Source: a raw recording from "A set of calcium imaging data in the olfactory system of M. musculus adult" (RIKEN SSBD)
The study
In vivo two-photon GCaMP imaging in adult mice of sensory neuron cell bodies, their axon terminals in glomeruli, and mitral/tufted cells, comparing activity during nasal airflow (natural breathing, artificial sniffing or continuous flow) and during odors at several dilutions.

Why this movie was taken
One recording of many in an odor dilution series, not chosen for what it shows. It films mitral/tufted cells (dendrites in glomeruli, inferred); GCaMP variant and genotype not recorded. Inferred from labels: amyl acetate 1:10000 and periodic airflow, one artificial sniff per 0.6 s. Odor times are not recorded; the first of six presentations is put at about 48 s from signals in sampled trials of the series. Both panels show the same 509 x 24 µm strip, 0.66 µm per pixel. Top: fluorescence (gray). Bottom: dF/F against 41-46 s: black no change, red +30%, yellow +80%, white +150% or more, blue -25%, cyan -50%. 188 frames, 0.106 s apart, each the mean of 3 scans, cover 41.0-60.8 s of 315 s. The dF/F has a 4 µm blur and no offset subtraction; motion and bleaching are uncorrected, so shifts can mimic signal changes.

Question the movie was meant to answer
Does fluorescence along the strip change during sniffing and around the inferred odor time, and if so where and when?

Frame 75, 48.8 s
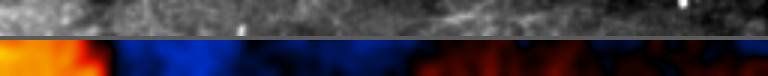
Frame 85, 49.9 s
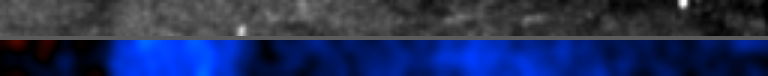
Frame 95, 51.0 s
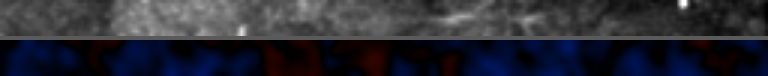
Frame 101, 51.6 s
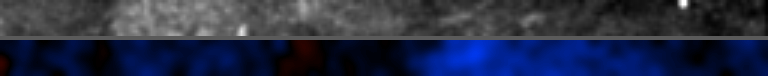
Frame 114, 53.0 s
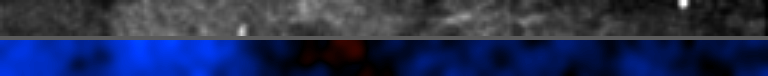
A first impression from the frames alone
The likely odor response lasts only two sniffs, then even the airflow pulse is depressed. Frames: the edge glomerulus peaks near +90% at 48.9 s and +75% at 49.6 s. At 50.0 s it is already below its average and at 50.2 s it only regains it. It is about a fifth low at 50.5 and 51.2 s, and its airflow pulse is back to its earlier size by about 52 s. The first and fibrous glomeruli keep pulsing throughout. Knowledge: receptor adaptation and interneuron inhibition can both cut dendritic calcium after strong drive. Inference: a brief response followed by loss of the ordinary airflow pulse suggests local depression of that channel. Odor ending alone would remove the enlargement but would not explain pulses smaller than before odor.

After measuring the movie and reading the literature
One weak air pulse follows the odor burst
In one recording of a mouse smell-processing unit, two strong sniff-locked responses (probably to an odor) were followed by a single weakened response to plain airflow, while neighbouring units responded normally to that same sniff; this was seen once and its cause is untested.

This rests on one event: one sniff, in the only strongly responding glomerulus, in one of six inferred presentations. No other presentation, blank, valve or airflow record was available, so odor as the trigger and any mechanism are untested.

Without odor, the edge glomerulus brightens modestly with each artificial sniff: 12 pulses average 0.285±0.035 in dF/F. At 48.95 and 49.54 s it reaches +84% and +71%. The next pulse, at 50.22 s, barely returns to the baseline average (+0.8%) and measures 0.149, below 27 of 27 ordinary pulses.

That pulse sits on the falling tail of a large response. With the tail removed, its calcium drive is 0.48, against 1.00±0.09 before and 0.87±0.09 later. It is lower than 26 of 26 ordinary sniffs for all six decay times, by 4.1-7.0 SD against earlier sniffs but only 2.2-5.7 SD against later ones. Elsewhere on the strip, 312 ordinary tile-sniffs never fell below -2.5 SD.

Could processing have made it? Simulated data with the movie's 3-scan averaging and a normal pulse after two large responses gave a false deficit of at most 0.17, against 0.52 measured; slow decay gave an excess. The simulated odor pulse was too large, so this tests direction more than size. Motion stayed within about 0.2 um. The baseline window and excerpt cannot produce a single local dip, but the excerpt hides the other presentations.

The first reader's claim must be narrowed. The next two pulses, 0.237 and 0.249, are within the pre-odor range. Later pulses never quite regain the early level, so slow decline contributes. The first glomerulus also did not keep pulsing unchanged: its peaks fell to about +4% during both large responses, the lowest drive of 26 sniffs but only by 2.0 and 2.6 SD, and were normal on the edge's weak sniff. The fibrous and middle regions and right end were normal on that sniff, arguing against a weaker sniff throughout the nose.

The best reading is a short local after-effect of strong drive. Reduced sensory input is slightly favoured, because suppressed dendritic calcium is usually matched by suppressed glutamate input (PMC8059884); inhibition in the bulb remains possible (PMC8578712). Whether the odor ended after two sniffs or the cells adapted is unknown.

The nearest paper opened reports one-sniff history dependence of mitral/tufted spikes after concentration drops (PMC6397952). Only the weakened clean-airflow pulse in the responding glomerulus is left as new, and the likely source paper, which could not be opened, may already plot it. The deciding test is to align all six presentations with blanks and image receptor terminals there.

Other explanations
1. Overlap of the decaying odor tail with the next pulse. For: it flattens the rise, and a 0.15 s decay gave a false deficit of 0.17 in simulation. Against: the peak is below all 27 ordinary peaks, and slower decay biases upward. Sole cause about 0.1.
2. Altered airflow at valve switching. For: no flow record. Against: other regions are normal on that sniff. A change affecting one receptor type cannot be excluded. About 0.1.
3. Ordinary variation plus slow decline. For: earlier pulses range 0.21-0.33, later drive is 13% lower, and only -2.2 SD against later sniffs at the fastest decay. Against: outside 27 of 27 pulses; 312 placebo tile-sniffs never pass -2.5 SD. About 0.07 for the first sniff; preferred for the second and third.
4. Motion, focus or bleaching. Against: shifts within 0.35 px, normal neighbours, quick recovery. A focal change is not directly tested. About 0.02.
5. Low residual odor suppressing this channel while clearing. Not separable; counted under inhibition.
6. Odor still on, with complete adaptation by the third sniff. Valve closing is unrecorded, so 'lasts only two sniffs' may be a short pulse or adaptation. The mild fall from 84% to 71% and abrupt loss favour odor ending (about 0.8, inference).

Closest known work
Nearest: PMC6397952 (passages opened): mouse mitral/tufted spikes signal sniff-to-sniff concentration drops; responses to high-then-low odor differ from static low, recovery over the next sniff is incomplete, and history-dependent adaptation is proposed. Same: one-sniff memory after stronger odor. Differs: spikes, odor steps. Left as new: only the weakened odor-free airflow pulse in one glomerulus's dendrites, seen once.

PMC8059884 (passages opened): glutamate and calcium on mitral/tufted dendrites show adapting and suppressive patterns; suppressed calcium is nearly always matched by suppressed glutamate. Passages read concern the odor period.

PMC8578712 (passages opened): GABAB presynaptic inhibition sets input gain, but mitral/tufted suppression persists after its block. Mechanism only.

PMC4585128 (passages opened): 30 s odor reduces mitral/tufted glomerular responses for minutes, attributed to peripheral adaptation. Longer exposure, odor probes.

PMC6597857 (passages opened): artificial inhalation; small transients just after odor are read as incomplete clearance, the opposite sign.

PMC13116878 (passages opened): airflow contributes to basal glomerular activity; no post-odor pulse in passages read.

PMC3610170 (passages opened): habituating sniff responses; stresses the need for sniff records.

PMC3578271 (passages opened): OFF and inhibited juxtaglomerular cells.

PMC8127944 and PMC7378796 (passages opened): nothing on this point in passages returned. PMC8275716: opened, no match.

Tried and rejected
Gray-panel dF/F gave peaks of +200% because the display floor inflates changes; the decoded dF/F panel was used. The first window script failed on an out-of-range region and was redone. Trough-to-peak rise gave -0.10 for the first post-odor sniff because the window began on the odor tail; replaced by flanking-trough amplitude and decay removal. Depression lasting to 51.5 s was rejected. My earlier '5-7 SD' was withdrawn as a general figure: it holds only against pre-odor sniffs and at the decay times first tried; against later sniffs, or with faster decay, it is as low as 2.2. Suppression of the neighbour during the odor is kept only as a side remark (2 of 2 sniffs, -2.0 and -2.6 SD).

